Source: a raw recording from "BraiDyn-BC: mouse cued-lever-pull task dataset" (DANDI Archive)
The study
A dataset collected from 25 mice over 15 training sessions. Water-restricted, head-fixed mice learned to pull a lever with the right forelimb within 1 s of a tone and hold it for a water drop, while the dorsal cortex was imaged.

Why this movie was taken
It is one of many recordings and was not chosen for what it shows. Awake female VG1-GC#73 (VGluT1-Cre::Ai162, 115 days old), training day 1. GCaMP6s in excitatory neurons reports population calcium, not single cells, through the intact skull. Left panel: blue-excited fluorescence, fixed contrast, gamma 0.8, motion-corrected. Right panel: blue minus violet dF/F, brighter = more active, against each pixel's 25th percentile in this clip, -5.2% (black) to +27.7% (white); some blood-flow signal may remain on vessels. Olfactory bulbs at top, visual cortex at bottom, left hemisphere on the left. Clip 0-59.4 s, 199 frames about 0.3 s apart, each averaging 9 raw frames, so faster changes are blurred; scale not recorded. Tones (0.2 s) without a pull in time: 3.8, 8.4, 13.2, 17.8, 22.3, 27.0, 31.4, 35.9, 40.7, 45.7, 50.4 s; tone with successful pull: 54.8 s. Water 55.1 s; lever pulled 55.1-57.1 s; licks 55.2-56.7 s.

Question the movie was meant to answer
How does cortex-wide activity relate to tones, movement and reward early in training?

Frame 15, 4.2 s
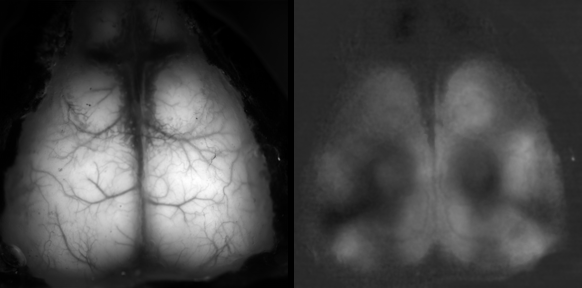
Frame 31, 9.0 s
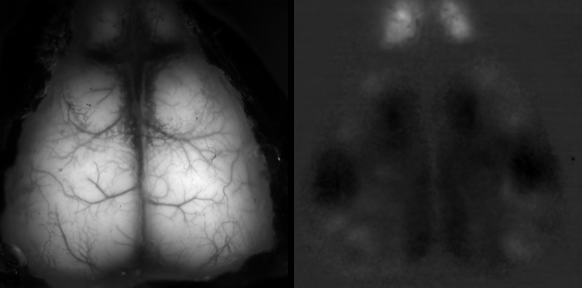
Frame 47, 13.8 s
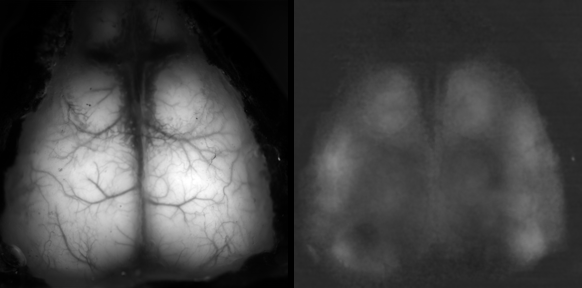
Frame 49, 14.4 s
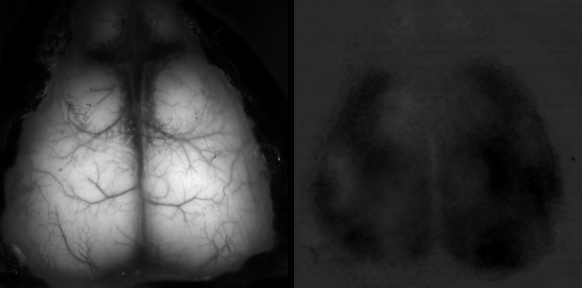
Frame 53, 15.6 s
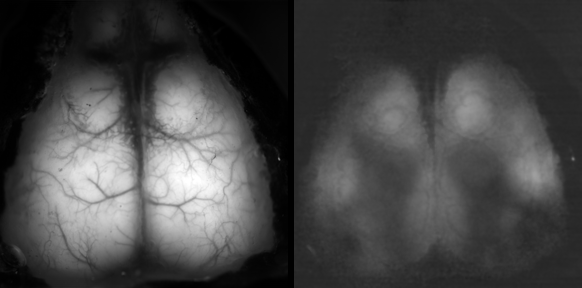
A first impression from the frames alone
Limb-trunk cortex switches between a quiet hole and an isolated active island, as if it runs about half a second or more behind the rest. Frames: the same paired oval territory is a trough inside active cortex at 4.2, 9.9, 25.2, 28.8 and 53.4 s, and an active island inside quiet frontal and whisker cortex at 23.4-23.7, 36.9-37.2 and 58.5 s. At 4.2-4.8 s and 26.4-27.0 s the hole fills while neighbours are already active, and the notes report the same at 53.4-53.7 s. Inference: one delay could give both patterns, with late recruitment making the hole and late release making the island. State drive would reach frontal, whisker and midline cortex first, and limb-trunk cells would join with postural change or feedback. Active suppression of limb-trunk cortex during whisking or orienting is the rival. The notes link the area to movement but do not join the two patterns into one sequence.

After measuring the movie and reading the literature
Limb-body cortex lights up with body movement
In 6 of 6 movies from four mice, a paired patch in the presumed limb and trunk region of cortex stood out as bright when the body moved and tended to be a dark hole when other cortex was active but the body was still, a pattern that a single delay does not explain.

First, what could not be tested: whether movement, feedback or arousal causes the pattern. Movement is available only in 2 s bins, frames are 0.3 s averages, and no face or paw video was available.

The picture is real. The paired oval in presumed limb-trunk cortex is dimmer than its neighbours at 5 of 5 named holes and brighter at 3 of 3 named islands. The hemispheres agree (r 0.95), and uncorrected blue fluorescence shows the pattern except at 58.5 s, whose island depends on violet subtraction. Averaging can blur timing but cannot make this map.

One delay does not explain it. Limb-trunk cortex trails frontal cortex by about 0.46 s but is nearly synchronous with visual cortex. Only 19% of 16 surges show a rise lag of 0.5 s or more. In the main clip, lags add little (cross-validated R2 0.11 to 0.16), movement much more (0.51; shifted control at most 0.12). Islands last for seconds. Two mice have no lag yet show holes and islands, and holes precede islands above chance in 0 of 5 other movies (p 0.06 here).

What organises the pattern is movement. The limb-trunk-minus-surround index tracks the load sensor in 6 of 6 movies from four mice (rho 0.73-0.85; shifts at most 0.41). It survives dropping the busiest bins, moving the ROIs and using raw blue, and no other region is as strongly linked in any movie. In the main clip the surround is equally active still or moving (2.7, 2.8), while limb-trunk goes from 1.5 to 9.7.

Results against this: 24 of 152 hole frames fall in moving bins and 46 of 469 island frames in quiet bins; within quiet bins the link is inconsistent (rho -0.11 to 0.67); and outside the main clip movement improves prediction only slightly, in other6 no better than lags. So movement is the main organiser, not the whole story. A lag behind frontal cortex in quiet periods appears in 4 of 6 movies but 2 of 4 mice. Suppression is possible: limb-trunk often dips below its preceding level (8 of 11 main holes), but decay of earlier activity would look the same.

This is known biology. Forepaw and hindpaw cortex activates in locomotion while frontal cortex barely changes, and frontal, lateral somatosensory and visual cortex fluctuate at rest (PMC10592480). Limb areas best decode moving versus resting (PMC10986998). The source paper reports movement-related somatosensory traces without the hole. Only the mouse-dependent quiet-period lag is left open.

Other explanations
1. One fixed delay as the cause of both patterns, about 5%. For: a still-period lag behind frontal cortex is above zero in 4 of 6 movies (main, other6, other4, other5; 0.3-0.6 s, though the other6 interval reaches 0), whole-clip 0.50 s in other5, and its event peak lag is 0.9 s. Against: zero lag in other2 and other3, which still show holes and islands; lags differ by region (0.46 to 0.07 s in main); fixed lag raises main R2 only 0.20 to 0.23 (in-sample); islands last 3.9-13.5 s; holes precede islands above chance in 0 of 5 others.
2. Late recruitment as a minor addition, about 45% in mouse #73. For: 4.2-4.8 and 26.1-27.0 s holes fill while neighbours are active; still lag to frontal 0.3 s in its three movies. Against: the lag to whisker cortex is weaker and its interval includes 0 in all three.
3. Active suppression in whisking or orienting, about 10%. For: in 8 of 11 main holes limb-trunk is below its level 1-2 s before (median -3.2, 10th percentile); likewise 6 of 6, 9 of 13, 8 of 9 in other4, other2, other5. Against: decay of earlier activity gives the same; 6 of 11 in other3 (median -0.3). The 25th-percentile baseline cannot show absolute suppression.
4. Blood-flow or processing artefact, about 5%, excluded for most frames by raw blue, not for 58.5 s. Nine-frame averaging (0.3 s) and 2 s movement bins blur timing and could turn short lags into 0 or 0.3 s, but cannot create the spatial pattern.

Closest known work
PMC10592480 (opened at matching passages), nearest: wide-field imaging in awake mice. Same: forepaw and hindpaw sensory regions activate strongly in locomotion with minimal net change in anterior lateral frontal cortex; at rest, strongly varying activity in anterior lateral frontal, lateral somatosensory and visual cortex. Together these predict islands and holes. Differs: wheel running, no hole/island index. Left as new: only the small, mouse-dependent lag behind frontal cortex when still.
PMC10986998 (opened): same: somatosensory forelimb and hindlimb areas are most informative for moving versus resting. Differs: treadmill decoder, no hole.
PMC11136495 (opened): same: neurons correlated with arousal/movement concentrate in M1 and upper/lower-limb somatosensory cortex. Differs: two-photon, one example session for that statement.
PMC12307678 (opened): source paper, Fig. 7 as above.

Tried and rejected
Hole-then-island pairing: 4 of 5 main islands follow a hole within 2.4 s, p = 0.06 against circular shifts; others p = 0.26 to 1.0 (other6 had no detected holes). Index against minus the surround's slope, as a delay predicts: r 0.11-0.39 in 6 of 6, positive but far weaker than movement. A finer movement proxy from edge pixels failed (rho -0.24 to 0.50) and was dropped. Olfactory-bulb signal correlates with the index (0.61), not pursued. An earlier draft said a 0.5 s lag repeats in 0 of 5; that held for the mean surround only and is corrected here, as other5 lags frontal cortex by 0.50 s.

